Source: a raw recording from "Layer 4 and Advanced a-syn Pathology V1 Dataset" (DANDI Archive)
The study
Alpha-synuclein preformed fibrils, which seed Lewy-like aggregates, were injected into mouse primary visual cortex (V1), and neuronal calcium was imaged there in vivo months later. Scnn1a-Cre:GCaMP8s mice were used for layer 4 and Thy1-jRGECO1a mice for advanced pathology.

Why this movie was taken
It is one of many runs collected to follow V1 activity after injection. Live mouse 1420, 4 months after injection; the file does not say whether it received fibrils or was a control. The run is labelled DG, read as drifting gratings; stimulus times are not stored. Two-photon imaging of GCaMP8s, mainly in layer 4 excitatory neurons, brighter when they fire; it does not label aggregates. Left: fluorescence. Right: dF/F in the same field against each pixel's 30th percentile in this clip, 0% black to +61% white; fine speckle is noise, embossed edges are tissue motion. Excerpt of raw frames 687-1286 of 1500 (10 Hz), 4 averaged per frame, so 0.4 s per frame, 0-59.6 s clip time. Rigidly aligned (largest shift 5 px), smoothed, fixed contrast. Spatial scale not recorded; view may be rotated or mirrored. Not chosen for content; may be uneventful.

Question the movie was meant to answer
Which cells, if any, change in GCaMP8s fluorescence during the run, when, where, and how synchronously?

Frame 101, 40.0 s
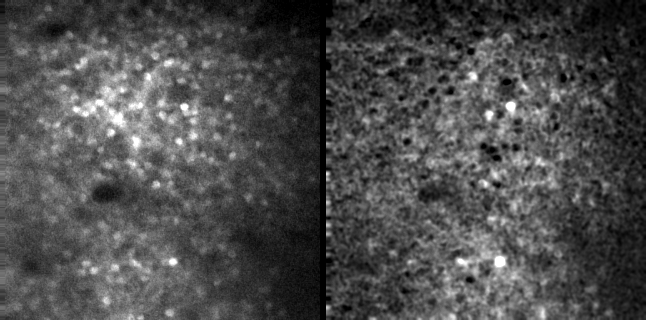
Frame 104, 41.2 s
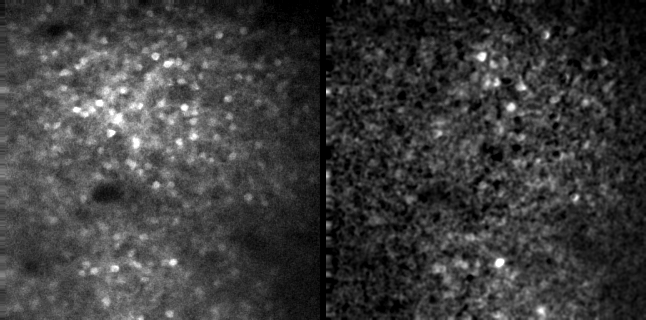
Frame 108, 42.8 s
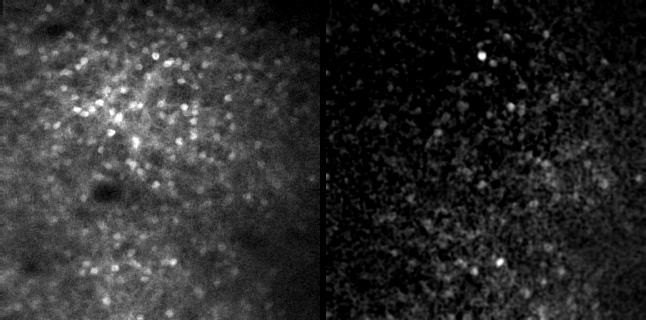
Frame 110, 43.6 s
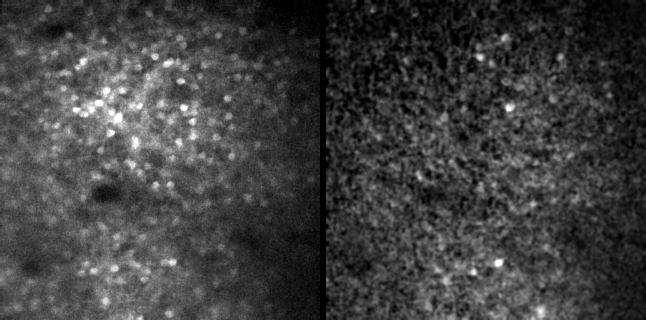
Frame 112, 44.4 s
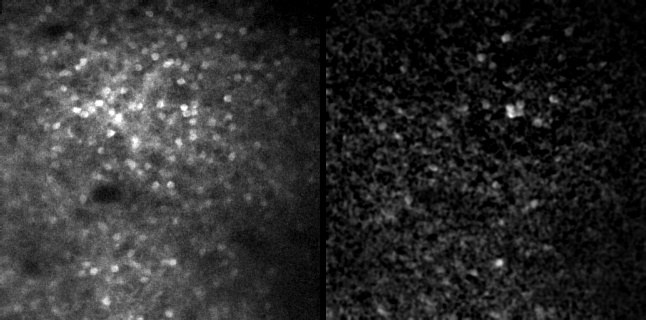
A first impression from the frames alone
The same scattered neurons seem to take part in two separate active episodes, with the dominant cell swapped. Seen: several somata raised at 40.0-45.6 s are raised again, at matching positions, between about 52.4 and 57 s. They are quiet or weak in the shown lulls between. In the lower cluster, one cell dominates at 40.0 s and its neighbour is weaker; at 54.0-54.4 s that neighbour dominates, and by 56.0 s the first is bright again. The notes mostly treat these as independent scattered cells. Established: cortical neurons can reactivate as recurring ensembles, and cells tuned to one grating respond each time it repeats. Inference: this may be a recurring ensemble with variable leadership. The main alternative is that the same tissue plane returned to focus. Against focus alone, similar dark spots reappear at 58.8 s while the persistent lower soma is not bright.

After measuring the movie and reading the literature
Overlapping V1 neurons brighten in two active periods
In one minute of mouse visual cortex, four named neurons and many others brightened in two active periods about 15 seconds apart, with a different neuron brightest each time, but part of that population stayed raised in between, so this may be one active state with two peaks.

Neurons in visual cortex can brighten together because they like the same pattern or because the animal becomes more alert. The question was whether four scattered somata truly reactivated, and whether this implies an ensemble with a changing leader.

All four did brighten in both windows, near 40-45 s and 54-57 s, well above noise. The swap is real in the one pair examined: the right-hand lower cell was more than twice as bright at 40 s, its neighbour nearly twice as bright at 54 s, and they were equal at 55.6 s. They were not all quiet between: one peaked again at about 49.6 s, and another had been active at 12.4 s.

They belong to a larger event. Of 303 somata chosen without using activity, 62 passed threshold in both windows, against 34 expected. Measured from quiet baselines, 13-18 of the top 30 were shared, against 3 expected and at most 11 in earlier control windows.

The word 'separate' needs limiting. The population pattern persisted in the lull. When the second episode is measured from that lull, agreement falls to rho 0.13-0.53, with 7-14 shared top cells. My first estimate, 0.62, was inflated by a tissue jolt in the baseline. One elevated period with two peaks describes the data better than two independent recruitments.

Focus change is a weaker but live rival. Landmarks degraded slightly at 40 s, and removing components from unresponsive cells abolished the agreement. Against it, a real jolt dimmed 31% of somata in absolute light, the episode only 1%, and earlier poorly matched frames do not carry the pattern. No depth stack can settle it.

The ensemble reading is not established. Peak order did not repeat. One shared factor removes most of the agreement, though that test is partly circular; coupling measured earlier removes less. A possible 4 s rhythm hints at gratings but was chosen after inspection. Running and stimulus times are not stored.

A strong repeat appeared in 0 of 5 other movies once slow decline was controlled. In the same field the pattern returned only weakly.

No source paper was found. Recurring V1 groups under gratings are known in layer 2/3, and locomotion changes layer 4 responses much as in layer 2/3. I conclude that a shared drive, state or stimulus, acted on overlapping responsive cells, about 65% likely. This is ordinary, and says nothing about fibrils.

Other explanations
(1) FOCUS OR TISSUE MOTION as main cause: about 15%, raised because the pattern is sustained, as a depth step would be. FOR: inactive-cell landmark correlation falls 0.98 to 0.94 at 40 s; removing 3-5 inactive-cell components gives rho -0.08 and -0.31 (those cells may carry activity or oversubtraction); among the 100 least responsive cells 48% at 40 s and 30% at 54-56 s fall more than 5% after partial neuropil subtraction, v 57% in the jolt; correlation falls from 0.74 to 0.53 when only well-matched frames are kept, though just 8 and 3 frames remain. A first version of that test gave 0.16 to -0.17; it used a lull baseline, which a check shows lowers rho even without frame selection. AGAINST: in absolute light only 1% of somata lose more than 5% at 40 s, v 31% in the jolt, and change is skewed upward (1.23 v 0.04); poorly matched earlier frames do not carry the pattern (rho -0.28, -0.07); partial r 0.41 after the jolt patterns; cells peak at different times. No depth stack exists, so a contribution is not excluded.
(2) NEUROPIL CONTAMINATION: about 5%; rho 0.56 with full subtraction.
(3) SPECIFIC ENSEMBLE with variable leader beyond state and tuning: about 8%. Partial r 0.35 after the 10-16 s and lull responses, but tuning would do this too.
(4) FIBRIL EFFECT: untestable, treatment unstated (about 2%).
(5) DATA PROCESSING: per-pixel baseline display cannot create it, since traces were remade from the fluorescence panel with fixed contrast; averaging to 0.4 s hides finer order; the 60 s excerpt gives only two strong peaks, so recurrence frequency is unknown; single-plane imaging leaves depth open. No duplicate frames, 0.1% saturation. About 5% as sole cause.

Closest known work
NEAREST: PMC8376248 (opened at keyword passages): coactive layer 2/3 groups in awake mouse V1 recur in spontaneous and drifting-grating activity and many persist across days, with shuffling and locomotion checks. Same: recurring membership. Differs: layer 2/3, GCaMP6, longer sessions, known stimuli, no fibrils. Left as new: only a single example mainly in layer 4 in a fibril-study mouse, which is not a new phenomenon.
PMC5030095 (opened at passages): locomotion raises visual responses of excitatory V1 cells, no significant layer 2/3 v 4 difference; running was measured there.
PMC8643497 (opened at passages): striatal fibrils raise activity and whisking-related correlation in layer 2/3 somatosensory cortex; different area, injection, layer and age.
PMC6971207 (opened at passages): Scnn1a-Cre layer 4 calcium responses to gratings, one-photon prism imaging, different question.
Openings only, not opened: PMC11575896 (shared gain in V1), PMC13171287 (population coupling in macaque), PMC7318612 (axial motion artefacts).

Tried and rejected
Own-baseline rho 0.62 as the headline: withdrawn, inflated by jolt frames. Repeat in rec_16238809 and rec_16238722: withdrawn after the drift-robust test. Fixed order: not found. Robust stimulus period: fixed-band hint only. Residual in-plane shift: at most 0.5 px. Covariates as sole cause: partial r 0.53. Depth regression, stimulus alignment and all 1500 raw frames: not possible with the data supplied. A check failed on syntax and was rerun as a check.

